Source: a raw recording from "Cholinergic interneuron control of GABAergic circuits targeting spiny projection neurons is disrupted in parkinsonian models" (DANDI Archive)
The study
Cholinergic interneurons release acetylcholine, which acts on GABAergic interneurons that regulate spiny projection neurons. The authors ask how this circuit works in healthy mice and in Parkinson's models.

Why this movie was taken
It is one of many repeated trials collected to compare electrically evoked acetylcholine release between groups. This is a control mouse (male, C57BL/6, wild type; mouse 2, slice 1, field 1, trial 2). Striatum in a live 280 µm sagittal slice is imaged by two-photon (920 nm) with GRAB-ACh3.0, a membrane sensor that brightens when it binds extracellular acetylcholine. Left: fluorescence, fixed contrast. Right: dF/F against the 3 s before the pulse, from -20% (black) to +150% (white). The field is a disc 50 µm across; black corners and central dot are unscanned. The clip runs 0 to 10.99 s, 215 frames, about 0.05 s apart. One electrical pulse is logged at 4.95 s, from a bipolar electrode outside the field. Smoothing over 3 frames slightly blurs timing; the right panel is heavily smoothed in space. Fine flicker is photon noise; motion and bleaching are uncorrected. Any drug used in this trial is not stated. No cells are labelled.

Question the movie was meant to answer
Does the acetylcholine signal change around a single electrical pulse and, if so, when, where, by how much and for how long?

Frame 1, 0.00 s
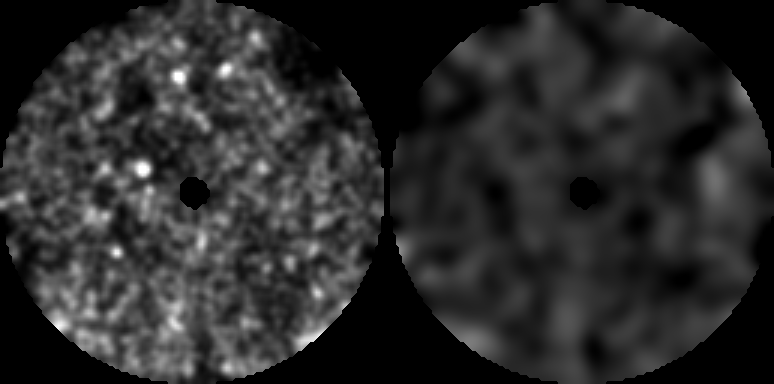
The striatal neuropil is at rest, about 5 s before the pulse, with acetylcholine near its own resting level. Cholinergic interneurons are a small fraction of striatal neurons, but their axons branch densely, with release sites every few micrometres (PMC9142149), so any 50 µm disc should hold many. In other slice work these cells fire spontaneously, muscarinic autoreceptors restrain their release, and acetylcholinesterase rapidly breaks down the transmitter. What escapes acts on muscarinic receptors and on the nicotinic receptors of GABAergic interneurons, which in turn inhibit spiny projection neurons.

GRAB-ACh3.0, built on a muscarinic M3 receptor, reports acetylcholine reaching the membranes that carry it. Its fine, grainy signal fills most of the field, as expected for sensor spread over tangled processes. The darker gaps, including one near the upper right margin, are probably cell bodies, vessels or fibre bundles with little sensor. The few bright spots could be sensor clumps or autofluorescence, and need not be release sites.

The whole field starts about 7% above the later reference period, evenly enough that bleaching or settling explains it better than extra acetylcholine. Faint local patches are within what photon noise would give. Zero on this map means unchanged, so tonic acetylcholine may still be present. The pulse will test how much more the local axons release when driven together, and how quickly it is cleared.

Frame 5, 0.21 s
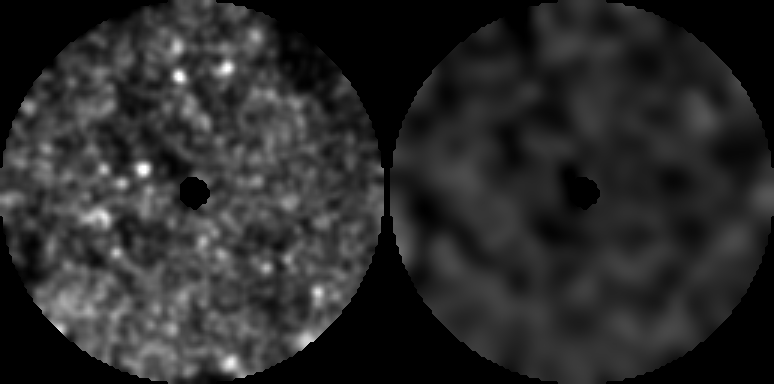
The striatal neuropil stays at rest, and no acetylcholine release stands out from the noise over these 0.2 s. Faint dF/F patches appear and fade at different places within a frame or two, and none grows or spreads as transmitter leaving a release site might.

The cholinergic axons need not be silent. In other slice work these interneurons fire a few times per second, so each would produce about one spike, or none, in this interval. Unsynchronised release from scattered varicosities, quickly broken down by acetylcholinesterase, could be too small or brief to detect here, or could be part of the steady level that dF/F sets to zero.

The brightest spots stay in place without matching hot spots in dF/F. This fits sensor-rich membrane or autofluorescence better than bursts of release, though it does not identify them.

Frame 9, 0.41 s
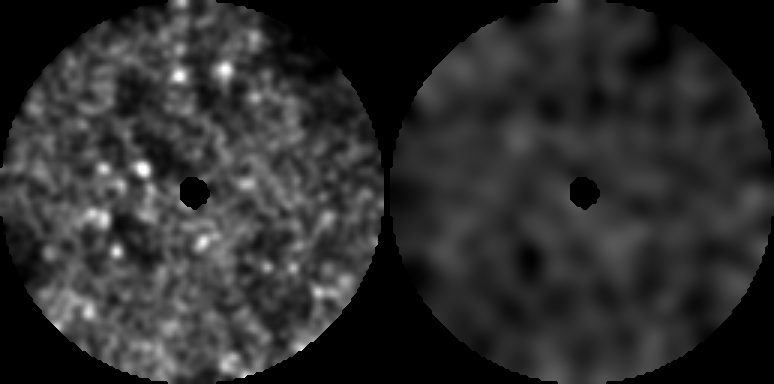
The striatal neuropil stays near its acetylcholine resting level, with no release event that can be told from noise. The best local candidate is a dF/F patch up and to the left of the centre, present from about 0.31 to 0.41 s and some 20–25% above the rest of the field at its strongest. It does not spread, and it lasts about as long as the three-frame smoothing would stretch a chance fluctuation. It also lies in or near a dim part of the neuropil, where little sensor means that a few extra photons make a large fractional change.

The field as a whole also lifts by a few percent, from about 5% at 0.26 s to 10% at 0.41 s. Weak, loosely synchronous release could do this, but so could a small shared fluctuation in excitation or detection, and one brief lift cannot separate them.

A spontaneous release from one cholinergic varicosity could look like the local patch, so a return at the same place would make release more likely. The cholinergic axons show no firing together strong enough to raise acetylcholine clearly across the field.

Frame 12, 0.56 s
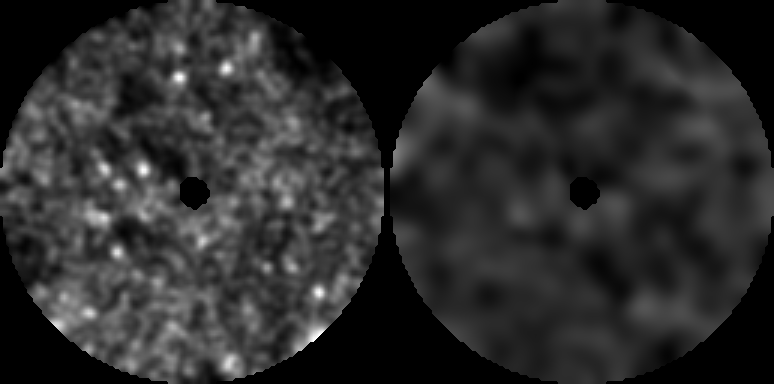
The cholinergic axons still show no release that stands out clearly from the noise, and acetylcholine stays near its resting level across the neuropil. The candidate patch up and to the left of the centre fades after 0.41 s and has not returned by 0.56 s, which weakens the case for it being a varicosity that releases repeatedly, though a single release followed by rapid breakdown cannot be excluded.

A new faint patch in the upper right of the neuropil lasts from about 0.46 to 0.56 s, but it does not spread and lasts no longer than the smoothing could stretch a chance fluctuation. A brighter patch has just appeared at the left margin and reaches about 40% above the rest of the field, but the scan's edge is also its noisiest part. The field as a whole has slipped back from its lift at 0.41 s to about 6% above the reference level, the same small offset as at the start, so any spontaneous firing is probably too sparse or unsynchronised to lift acetylcholine across the field.

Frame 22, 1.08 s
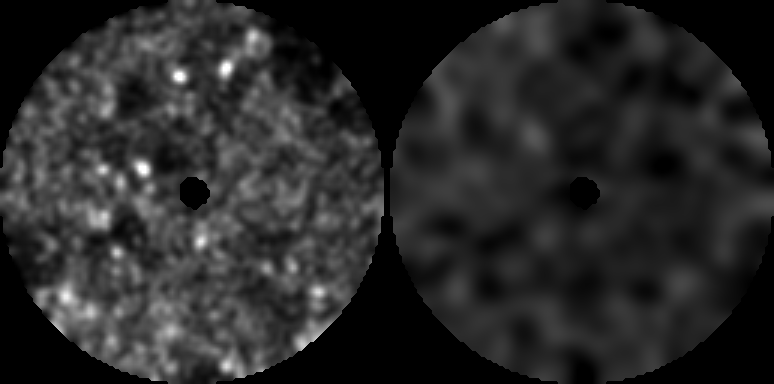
The striatal neuropil remains near its acetylcholine resting level through 1.08 s, with no coordinated release from the cholinergic axons. The one place worth following is again up and to the left of the centre, where a dF/F rise reappears at about 0.7 s and stays above its surroundings in nearly every frame until 1.08 s, typically by 10–20%. Any single frame of it could be noise, but noise should not keep the same sign at one place for this long, so something there probably differs from the reference period.

A varicosity releasing repeatedly is one possibility, but the rise does not grow or spread. It lies in dim neuropil beside a bright spot, where a very small change in the focal level of that structure would give the same result; sideways movement of the tissue is negligible. Further left, a dip at 0.92–0.98 s is at least as marked as that rise, and acetylcholine release cannot explain a dip. The patch at the left margin has faded. The field's overall offset is also shrinking, to about 4% by now, as bleaching or settling would make it.

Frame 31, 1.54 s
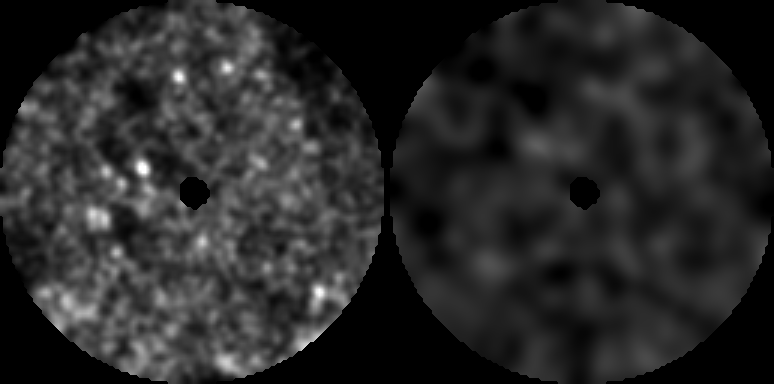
The striatal neuropil still shows no coordinated acetylcholine release, but the weak rise up and to the left of the centre persists. It is seen from 1.08 to 1.54 s, shifting and changing shape within a few micrometres, and stays about 10–25% above the rest of the field. Together with its earlier phase it has now lasted most of a second, which chance photon noise would be very unlikely to produce.

A varicosity releasing repeatedly could raise acetylcholine there, but a single release should rise quickly, then decay, and this patch does neither clearly. A dip of similar size also recurs about 5 µm above it, in the dim gap, at 1.23 s and from about 1.39 to 1.54 s. Release cannot lower the signal beside it, so the pair is probably better explained by a slight local change of focal level than by acetylcholine. These moments also precede the 1.95–4.95 s reference period, so slow change can leave a lasting offset, as it does for the whole field, which has sunk from about 7% to 3% since the start. Elsewhere, patches come and go without spreading.

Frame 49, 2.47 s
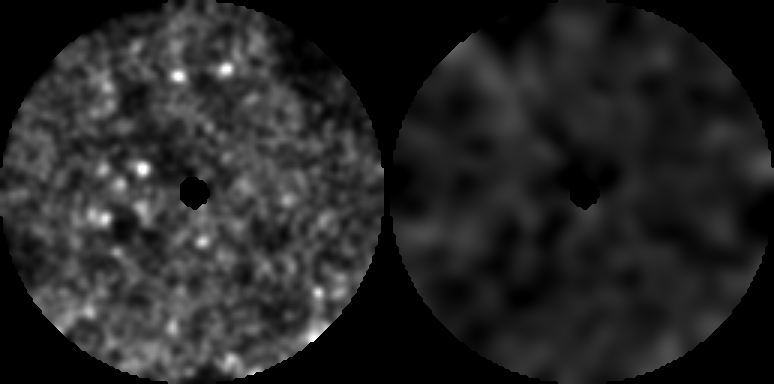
The striatal neuropil stays at its acetylcholine baseline through 2.47 s, with no sign that the cholinergic axons fire together. The weak rise up and to the left of the centre has gone by about 1.7 s. At most a fainter trace is seen near it at 1.85 s, again below a dip in the dim gap, and it does not persist. Having lasted about a second, it was too sustained for photon noise alone, yet its pairing with a dip still argues against a varicosity releasing steadily. A small, reversible change in the focal level of that spot is the likelier cause, and slow local release the less likely one.

At 2.47 s a faint band toward the upper left margin and a dip beside the central unscanned spot are new, brief and unmatched by any spread of signal. Since 1.95 s these moments belong to the reference period itself, so acetylcholine released steadily by spontaneous firing would be folded into zero. The map can show only departures from it, and the whole-field offset seen earlier has by definition shrunk to about zero.

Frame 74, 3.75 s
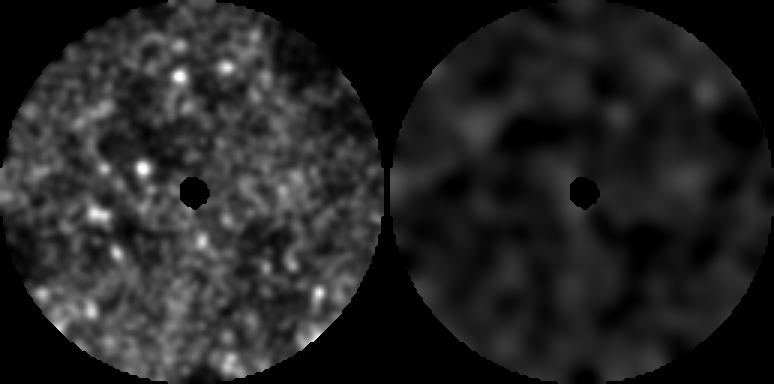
The striatal neuropil holds its acetylcholine baseline through 3.75 s, with neither a clear shared rise from cholinergic axons firing together nor a lasting field-wide fall. The largest shared departures are a lift of about 3% for a frame or two at 3.44 s and a dip of about 3% at 3.70 s, hundredths of a second long and small enough to be fluctuation in excitation or detection. At the few spikes per second typical of other slices, each active interneuron would probably have fired several times since 2.47 s, so any release is too small or too scattered in time to stand out. GRAB-ACh3.0 is also rather insensitive, half-saturating near 2 µM (PMC13174615), so low tonic acetylcholine, or a pause in it, could pass unseen.

The local patches still do not behave like release. In other fields of this study, evoked signals take roughly 0.15–0.27 s to halve, so a strong local release should fade over several frames at one place. The 2.47 s band instead comes and goes within a few frames. The patch to the upper left at 3.75 s is new and borders an equally marked dip in the sensor-poor gap, so noise remains likelier.

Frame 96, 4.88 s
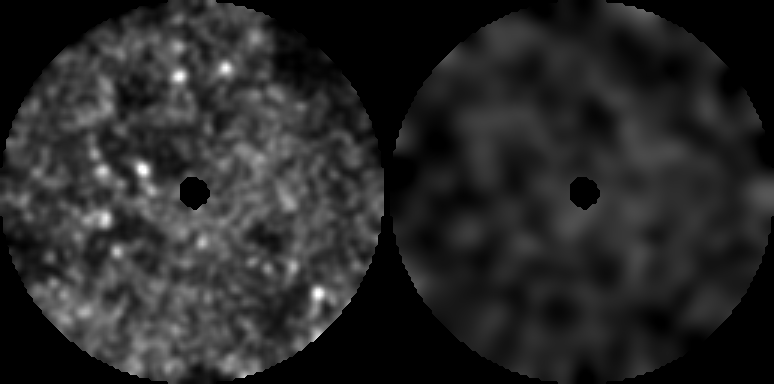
The cholinergic axons reach the moment of the pulse without any clear coordinated release, and acetylcholine stays close to its baseline across the striatal neuropil. The patch at the upper left at 3.75 s is gone by 3.85 s, dropping within a single frame, as smoothed noise does and a decaying sensor signal should not. A rise near that area at 4.31–4.42 s, again close to a dip in the sensor-poor gap, does not persist either, so noise remains the better reading. The field mean has meanwhile sunk about 2% below zero, continuing the slow decline that bleaching would give.

At 4.88 s, dF/F lifts to about 3%. The lift is confined to the inner part of the disc, where it is about 8–10%, while the outer part does not change. Other fields of this study show the same inner lift in the same frame, so it belongs to the pulse: the smoothing mixes in the next frame, which was being scanned when the pulse arrived at 4.95 s. It should not be counted as release before the stimulus.

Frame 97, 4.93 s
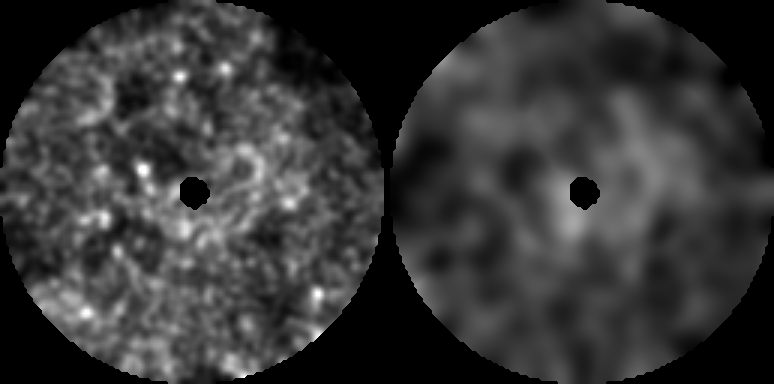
The cholinergic axons now appear to be releasing acetylcholine together, probably because the pulse has depolarised them and opened the calcium channels that trigger vesicle fusion. Within one frame dF/F rises to about 30–40% over the inner half of the disc and about 15% over the outer half, some 20% on average. It is highest, near 90%, just below and left of the unscanned centre, and an irregular band rises to its right. Unlike the earlier patches, this rise is shared and shows directly in the raw fluorescence, where sensor-bearing membrane right of the centre brightens around a dim core, possibly a small cell or process.

The label precedes the logged 4.95 s pulse, but each frame takes about 0.05 s to scan and smoothing mixes in the following one, so this need not be release before the stimulus; the faint lift at 4.88 s shares that origin. The centre also leads the margin at the pulse in other fields of this study, which points to the order in which the disc is scanned. The central emphasis is therefore no sign of denser release sites there or of acetylcholine spreading outward.

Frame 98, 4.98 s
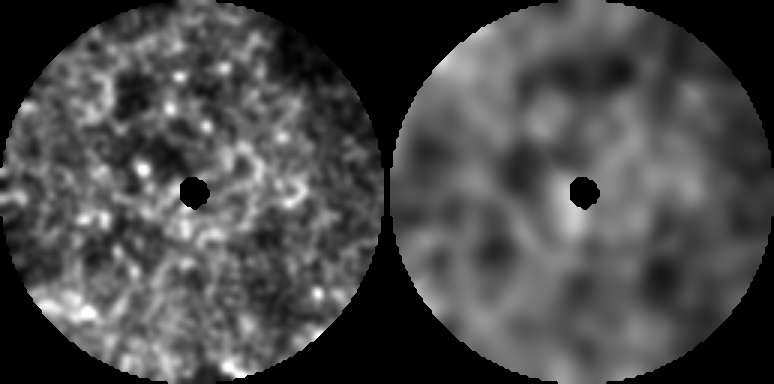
The cholinergic axons have now released acetylcholine across most of the field. dF/F averages about 42%, with half the neuropil between roughly 27 and 57%, and the peak just below and left of the centre exceeds 100%. The left and lower neuropil, which lagged at 4.93 s, has nearly caught up. Acetylcholine diffusing from one central source would probably not fill the disc this fast against acetylcholinesterase, so many varicosities driven together by the pulse is the likelier cause. The lag reflects scan order and smoothing, with sensor binding perhaps still under way.

The rise remains uneven. Several gaps stay near zero, including one up and left of the centre, one near the top and another at lower right. Much of this silent tissue was nearly as bright as average before the pulse, so lack of fluorescence alone does not explain it: the fluorescence there may be autofluorescence or sensor that acetylcholine cannot reach, as inside a cell body, or release sites may be sparse. The bright spots near the top and left of the centre also fail to brighten, which favours autofluorescence or unresponsive sensor. The strong rise at the upper left margin may be partly an edge effect.

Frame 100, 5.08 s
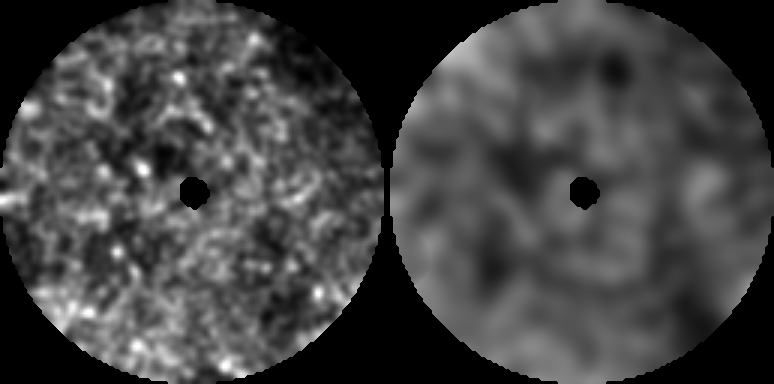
The striatal neuropil holds acetylcholine well above baseline, and the sensor signal has just passed its maximum. The field mean peaks at about 45% at 5.03 s, within about 0.08 s of the pulse, then falls to about 34% at 5.08 s, with most of the neuropil between 20 and 45%. The peak beside the unscanned centre, which is scanned ahead of the margin in its rise and so in its fall, drops furthest.

Acetylcholinesterase and diffusion are probably removing the transmitter now that the brief release is over. The high signal spans more than one scan, and the fall follows smoothly from it with no extra single bright frame, so a one-frame stimulus artefact is not needed to explain the maximum. Other fields of this study also peak at 5.03 s and turn down at once, so a fast decline is how this sensor and tissue behave. The ring right of the centre remains visible at 5.03 s and then fades with the rest, so it is responding membrane, though whether it outlines a cell is a guess. Broad elevation in the lower neuropil and a patch toward the right margin, near 60%, are further evidence of evoked release.

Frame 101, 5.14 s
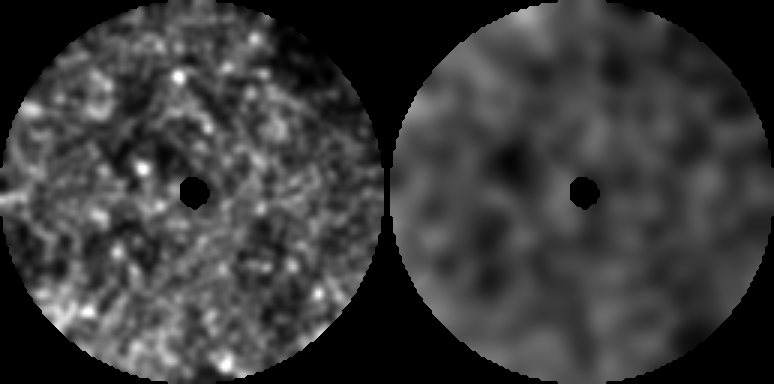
Acetylcholine is probably being cleared across the neuropil faster than the cholinergic axons replace it, as expected if one pulse drives a brief burst of release that acetylcholinesterase then breaks down. dF/F slips from about 34% at 5.08 s to about 25% at 5.14 s, with most of the field between 15 and 32%, still above the pre-pulse level. The fall is shared by the centre, right side and lower neuropil, so it does not look like transmitter moving from one place to another.

The sensor cannot dim faster than it releases its acetylcholine, so free transmitter may already be lower than this signal implies. The step is in line with the one before it: the signal keeps losing a similar fraction each frame, close to an exponential decline. The patch toward the right margin and the strip left of the unscanned centre persist, but weaker. The gap up and left of the centre is again near or below zero, as it has been since the pulse, so the tissue there is simply not responding.

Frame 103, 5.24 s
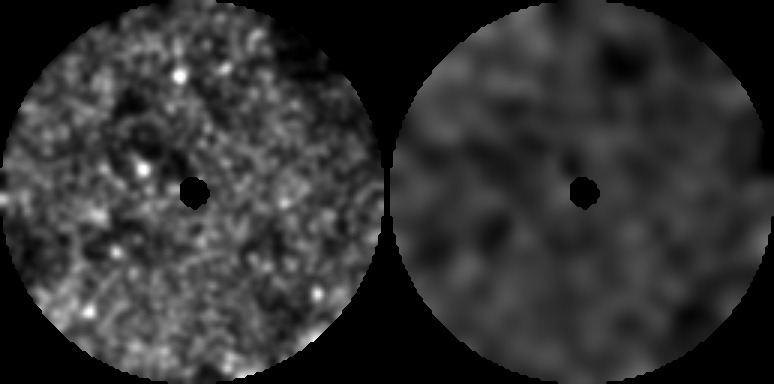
The striatal neuropil keeps losing its evoked acetylcholine signal, with no sign that the cholinergic axons release again. dF/F falls from about 25% at 5.14 s to 17% and then 14% at 5.24 s, still above the pre-pulse level over much of the field. Each step is smaller than the last, as in an exponential decline in which the same fraction is lost per unit time, and the signal has halved within about 0.13 s of its maximum. The centre, right side and lower neuropil fade together, as expected if acetylcholinesterase acts locally throughout the tissue. The strip left of the unscanned centre and the patch toward the right margin have nearly merged with their surroundings, so neither behaves like a lasting release hot spot.

The rate is a joint product of clearance and of the sensor letting go of acetylcholine. Other fields of this study halve in 0.15–0.27 s, so this one is at the fast end but not out of line, and a focus change or inflated peak is not needed. The gap up and left of the centre looks less distinct mainly because its surroundings have fallen toward it; it never rose.

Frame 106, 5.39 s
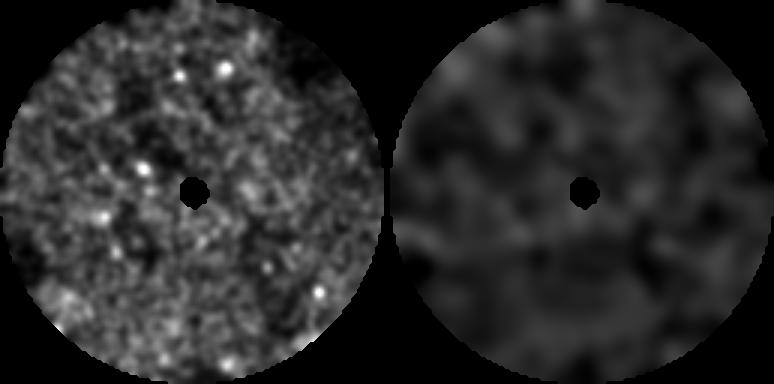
The striatal neuropil is returning toward its acetylcholine baseline about 0.45 s after the pulse, with no second wave of release from the cholinergic axons. dF/F barely changes from 5.24 to 5.29 s, then slips to about 6% on average, roughly 0–12% over half of the field, by 5.39 s. The shared rise is breaking up into weak patches and gaps much like those before the pulse. The flattening fits the tail of an exponential decline, as expected if acetylcholinesterase has removed most of the transmitter and the remaining sensor signal is dimming.

The patches up and to the left of the centre rearrange from frame to frame, so they do not mark varicosities still releasing. The bright spots behave differently from one another. One at lower left had brightened by about half with the pulse and is now fading with the rest of the field, so it carries responsive sensor. One near the top had dimmed during the response and is now back to its pre-pulse brightness, which acetylcholine binding cannot explain; noise or a slight focal change probably can. That change is too local to account for a decline shared by the whole field.

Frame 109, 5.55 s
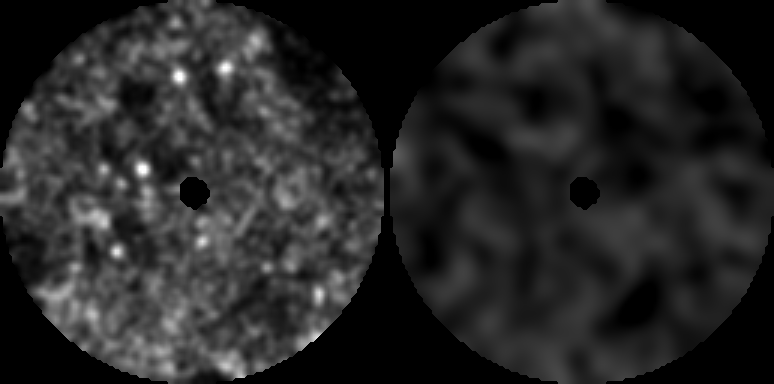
The striatal neuropil is now almost back at its acetylcholine baseline about 0.6 s after the pulse. Over half of the field dF/F stays within about 10% of zero, and the mean has fallen to about 1.5%. Because the field had already drifted about 2% below zero before the pulse, some 3–4% of signal probably remains, less than a tenth of the maximum. GRAB-ACh3.0 itself takes time to dim, so the acetylcholine pulse was probably shorter than this roughly half-second signal.

No second release follows. The small rise up and to the left of the centre at 5.44–5.50 s becomes a band below a dip in the sensor-poor gap, the pairing seen before the pulse, so noise or a slight focal change remains likelier than a releasing varicosity.

In other slice work, even one spike in a cholinergic interneuron can silence its neighbours for a while through GABAergic interneurons (PMC7547109), so a synchronous volley could be followed by a pause. No field-wide fall below the drifting baseline appears here, but a small loss of tonic acetylcholine could be hidden in this noise.

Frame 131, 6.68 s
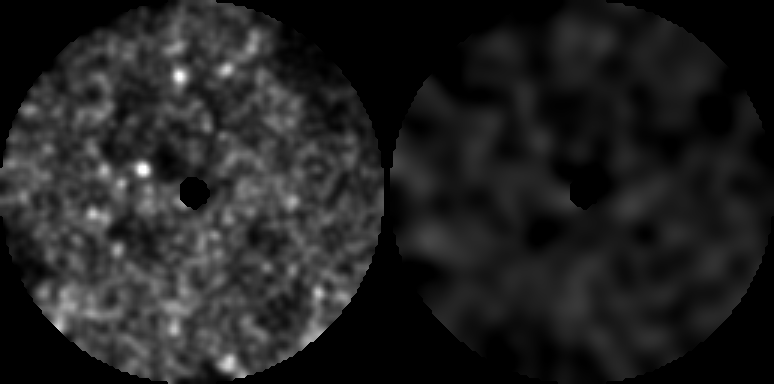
The striatal neuropil settles to its acetylcholine baseline from about 0.8 to 1.7 s after the pulse, and the cholinergic axons show no second synchronous release. The mean dF/F falls to about -2% by 5.75 s, which is its level just before the pulse. It then stays slightly above the expected slow drift, by about 2%, until roughly 6.3 s. That could be a faint tail of the evoked signal, but it is close to the size of shared fluctuations before the pulse.

Local rises still fail to behave like release. One below and right of the centre appears at 5.75 s and again at 6.11 s, but is not sustained between or after. A weak rise up and left of the centre, at the place that stood out before 1.7 s, is again slightly raised on average, without a release-like onset and decay. A brighter one at the left margin at 6.32 s is largely gone by 6.47 s, and is probably noise or an edge effect.

At 6.68 s more of the neuropil sits below zero, by about 3–4% on average. That is where the decline running since the start of the recording should have brought it, so bleaching or settling explains it without a pause in cholinergic firing. A pause too small to exceed about 1% is not excluded.

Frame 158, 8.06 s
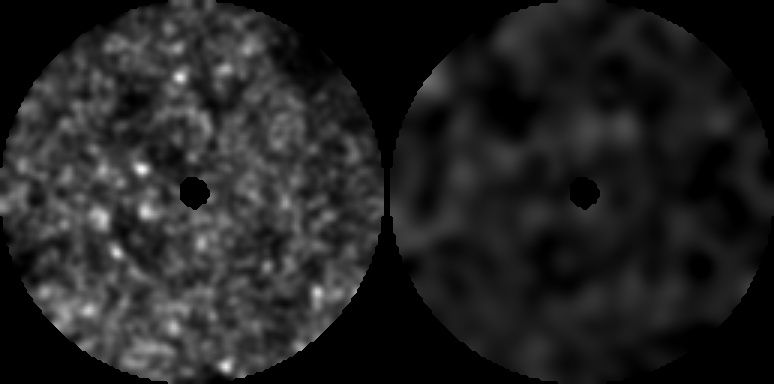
The striatal neuropil shows no delayed shared release from its cholinergic axons from 1.7 to 3.1 s after the pulse. The mean dF/F sits about 3–4% below zero throughout, on the slow decline that has run since the start, and neither deepens suddenly nor rebounds: 7.14 and 7.60 s look a little darker than 6.88 and 7.81 s, but the differences are within the flicker. That gives no support to a pause in firing followed by synchronous recovery, and bleaching within this interval adds only about 1%.

In behaving animals, pauses in these cells last about 0.2–1.0 s (PMC12711930), so if the pulse caused one, the interneurons have probably resumed spontaneous firing, too scattered in time to show here. Their terminals may still be depressed after the pulse, but only a second pulse could test that.

A patch right of the centre near 7.8–7.9 s is gone by 8.06 s, when two small rises appear above the centre. They are still too brief to call release.

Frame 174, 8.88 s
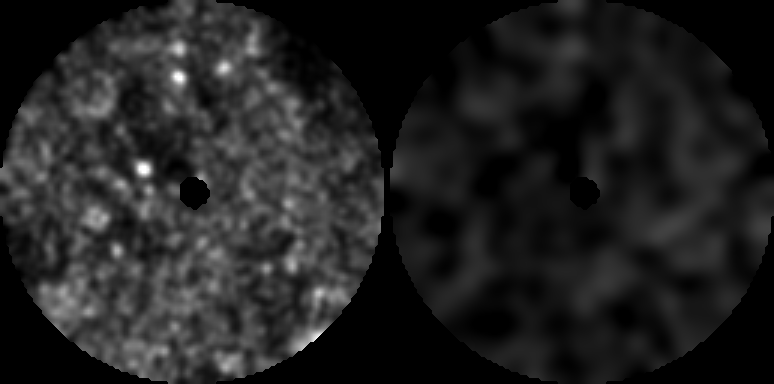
The striatal neuropil shows no late shared release of acetylcholine from 3.1 to 3.9 s after the pulse. The two small rises above the centre at 8.06 s are gone by 8.22 s, within the few frames over which smoothing would stretch a chance fluctuation, so they were probably noise.

A dip just above and left of the unscanned centre, seen at 8.73 s, is larger at 8.88 s, while faint streaks appear to the right. The dip borders the sensor-poor gap, where losing a few photons makes a large fractional change. A real local fall in acetylcholine is unlikely, since a pause in firing should lower the level more widely.

The bright spot left of the centre persists unchanged. It also failed to brighten when the pulse raised acetylcholine around it, so autofluorescence or unresponsive sensor is likelier than sensor-rich membrane. The field now sits about 4–5% below zero on its slow decline, which hides any small change in the tonic release the interneurons have resumed.

